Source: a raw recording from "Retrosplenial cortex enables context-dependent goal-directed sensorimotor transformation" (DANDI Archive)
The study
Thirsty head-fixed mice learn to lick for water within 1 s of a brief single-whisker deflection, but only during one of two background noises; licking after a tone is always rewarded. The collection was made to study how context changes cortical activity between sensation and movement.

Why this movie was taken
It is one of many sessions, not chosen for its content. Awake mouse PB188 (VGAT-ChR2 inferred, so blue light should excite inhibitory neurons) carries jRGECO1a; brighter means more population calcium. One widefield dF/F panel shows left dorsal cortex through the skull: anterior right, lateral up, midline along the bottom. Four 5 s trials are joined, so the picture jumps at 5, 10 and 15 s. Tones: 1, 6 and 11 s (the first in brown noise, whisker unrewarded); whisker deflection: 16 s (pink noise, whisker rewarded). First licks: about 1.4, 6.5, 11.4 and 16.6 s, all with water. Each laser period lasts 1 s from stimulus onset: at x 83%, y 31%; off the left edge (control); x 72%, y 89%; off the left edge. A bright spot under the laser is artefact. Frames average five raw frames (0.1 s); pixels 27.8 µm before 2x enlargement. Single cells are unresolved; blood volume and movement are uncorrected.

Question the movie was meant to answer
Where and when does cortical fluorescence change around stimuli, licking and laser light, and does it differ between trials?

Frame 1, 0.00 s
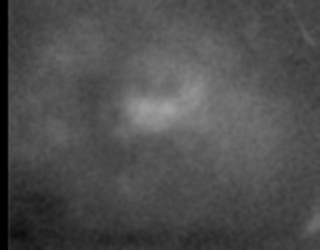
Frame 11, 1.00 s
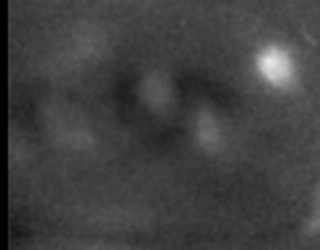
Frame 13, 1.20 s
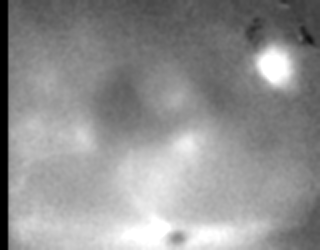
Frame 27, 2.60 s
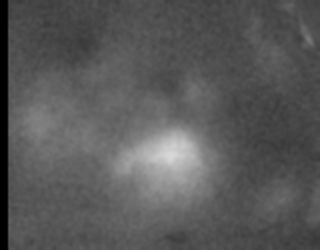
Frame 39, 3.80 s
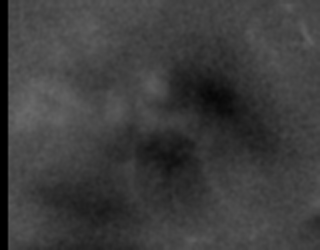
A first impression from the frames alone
Recurring deep lows in the licking network, flickering near 5 Hz with no cue. Seen: the band goes dark and partly refills on alternate 0.1 s frames before the first tone, by about 2 to 3.5% per frame, and the same band goes low in two later epochs and before the third tone. At 10.4 to 10.5 s neighbouring face and tongue-jaw zones take turns being low. Known: blood volume cannot change this fast, and awake rodents show few-hertz rhythms during immobility. Inference: this is an idling sensorimotor rhythm, or spike-wave-like or indicator-related aberrant discharge, in the network needed for the response. At 10 Hz sampling the true rate could be higher and aliased.

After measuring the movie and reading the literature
Waiting mouse's tongue-jaw cortex flickers; rhythm unproven
In some moments when a mouse's tongue-and-jaw cortex goes dim, its brightness jumps up and down several times a second; this happened in 4 of 19 dim stretches from three mice, and it is more likely irregular switching of resting cortex than a proven 5 Hz rhythm.

What speaks against the claim comes first. Only one of the main movie's five low stretches alternates, the low-state link is absent in that movie once lick periods are removed, and the calcium-insensitive mouse shows a link of the same sign though smaller. A peak test for 5 Hz is positive in two of four calcium movies and negative in two. Raw-rate frames, face video, breathing and LFP were unavailable.

What is seen: before the first tone, the band from tongue-jaw sensory through tongue-jaw motor to anterolateral motor cortex falls, rebounds, falls, rebounds and falls over frames 3-8, by 1.7-2.7 % per 0.1 s in tongue-jaw motor cortex, while retrosplenial and auditory cortex barely move. Laser and tone come later. Fine image detail is at its floor, though a displacement component correlates 0.54 with the band over those ten steps and 0.08 over all low frames. The lows at frames 37-57 and 106-110 are real but wander, and the deepest are clipped.

Across calcium movies, 4 of 19 low stretches alternate, in three of four movies and two of three mice; tdTomato gives 0 of 3. One of the four overlaps a remote laser. With the level measured from other frames and licking removed, tongue-jaw motor cortex is more variable when dim in three of four calcium movies, two of them lick-free. In PB187 this extends to whisker, retrosplenial and auditory cortex, so it is not a licking-network speciality there. The tdTomato signal is smaller (0.55 against 0.88-1.93), and it has deep slow lows in the same territory, so a slow low is no proof of silence, while 0.1 s reversals are unlikely to be blood.

What is inferred: with a 150 ms indicator half-decay, such falls need 6-7 % of active signal to be largely switched off. That suggests brief silence of tonic firing, like the fast synchronous fluctuations and up/down switching known in awake quiet mice. The task requires 2-5 s without licking, and orofacial cortex is suppressed when licking is withheld. Small unseen movement or breathing could do it too. Epileptiform indicator events fit poorly.

Averaging five raw frames cannot create reversals from a steady signal, but can fold 6-8 Hz down and weakens 5 Hz to 0.65. The nearest opened paper is PMC8253780; only the place and the optical view would be new. The source paper does not report it in the passages found. I judge it probably ordinary resting-cortex fluctuation in a less-described place, with a rhythm at about 12 %.

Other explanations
1. Small jaw, whisker, sniffing movement or breathing-locked neural activity (about 15 %): not testable without video; no stillness measure. Face and whisker S1 also jump in some bouts.
2. Genuine narrow-band 4-6 Hz idling rhythm (about 12 %). For: 5/2.5 Hz ratio in tongue-jaw M1 main 1.69, p=0.03; rec_16214071 1.72, p=0.02. Against: rec_16214104 0.69, p=0.38; rec_16214006 0.27, p=0.92; uncorrected. 5 Hz is the Nyquist limit; 6 Hz would appear as 4 Hz with gain 0.52, 7 Hz as 3 Hz with 0.38.
3. Brain displacement or optical artefact (about 6 %): floor-level fine detail in frames 2-10 against it; the 0.54 correlation over frames 1-11 for it; 0.08 over low frames against it.
4. Spike-wave-like or indicator discharge (about 3 %). Published events are >10 % bright flashes at 0.1-0.5 Hz over large regions; these are local lows with 1.5-3 % rebounds. Absence-type discharge is not excluded without LFP.
5. Blood volume: explains part of the slow lows (tdTomato reaches -2.8 % in the same band), unlikely for 0.1 s reversals; one control mouse. Remaining few per cent: mixtures.
6. Laser: not in main frames 1-9; a confound for rec_16214104 frames 161-170.

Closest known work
Nearest: PMC8253780 (opened, passages): awake mouse barrel cortex; quiet wakefulness has fast correlated synaptic fluctuations with coherence up to 7 Hz, reduced by whisking. Same: fast synchrony in quiet. Differs: barrel cortex, electrophysiology. Left as new: only the location (tongue-jaw to anterolateral band) and its view by widefield calcium, in 4 of 19 low stretches.
PMC5444901 (opened, passages): frequent up/down transitions in awake head-restrained mice in quiet wakefulness; no orofacial map.
PMC8285666 (opened, passages): tjM1/tjS1 transiently suppressed when licking is withheld, widefield and spikes; whisker-evoked, no flicker in passages read.
PMC12894671 (opened, passages): spontaneous and evoked 5 Hz bouts, voltage imaging, visual and retrosplenial cortex.
PMC5604087 (opened, passages): aberrant GCaMP6 events; differ in sign, size and rate.
PMC6181368 (opened, passages): jRGECO1a kinetics.
PMC7683574 (opened, passages): 4-12 Hz cerebellar rhythm, immobile rat.
PMC6476345 (opened, passages): synchronized-state populations, rat.
PMC5368652 (search summary only, not opened): 1-5 Hz respiration-locked mPFC rhythm in immobility.

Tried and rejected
All measurements against the reading: no separated peak in whole-trial spectra; AR(1) test negative in 2 of 4 calcium movies; no lag along the band; 15 of 19 calcium low stretches do not alternate; independent-level test null in main; tdTomato same-sign links; cortex-wide effect in PB187; 0.54 displacement correlation over frames 1-11.
Withdrawn: the claim that low-state variability is larger in all four calcium movies because of state. The first measure (1.82/0.73, 2.20/0.69, 2.10/0.68, 1.29/0.67) mixed lick periods and let dips select themselves; tdTomato gave 0.73/0.21 by that measure. A check replaces it.
Conditional spectra share that weakness. rec_16214088 had more power above 2 Hz when low but no 1.67 Hz alias peak; inconclusive.
Processing: 5-frame averaging cannot invent the reversals in a steady signal, but attenuates (gain 0.65 at 5 Hz) and can alias 6-8 Hz down. A constant per-pixel 25th-percentile and session F0 subtraction cannot make flicker. Clipping at -3 % can flatten deep frames, lowering variability there. Four joined 5 s excerpts limit counts; joins were excluded from a check.
All ten searches used; none found an orofacial idling rhythm in mouse cortex.

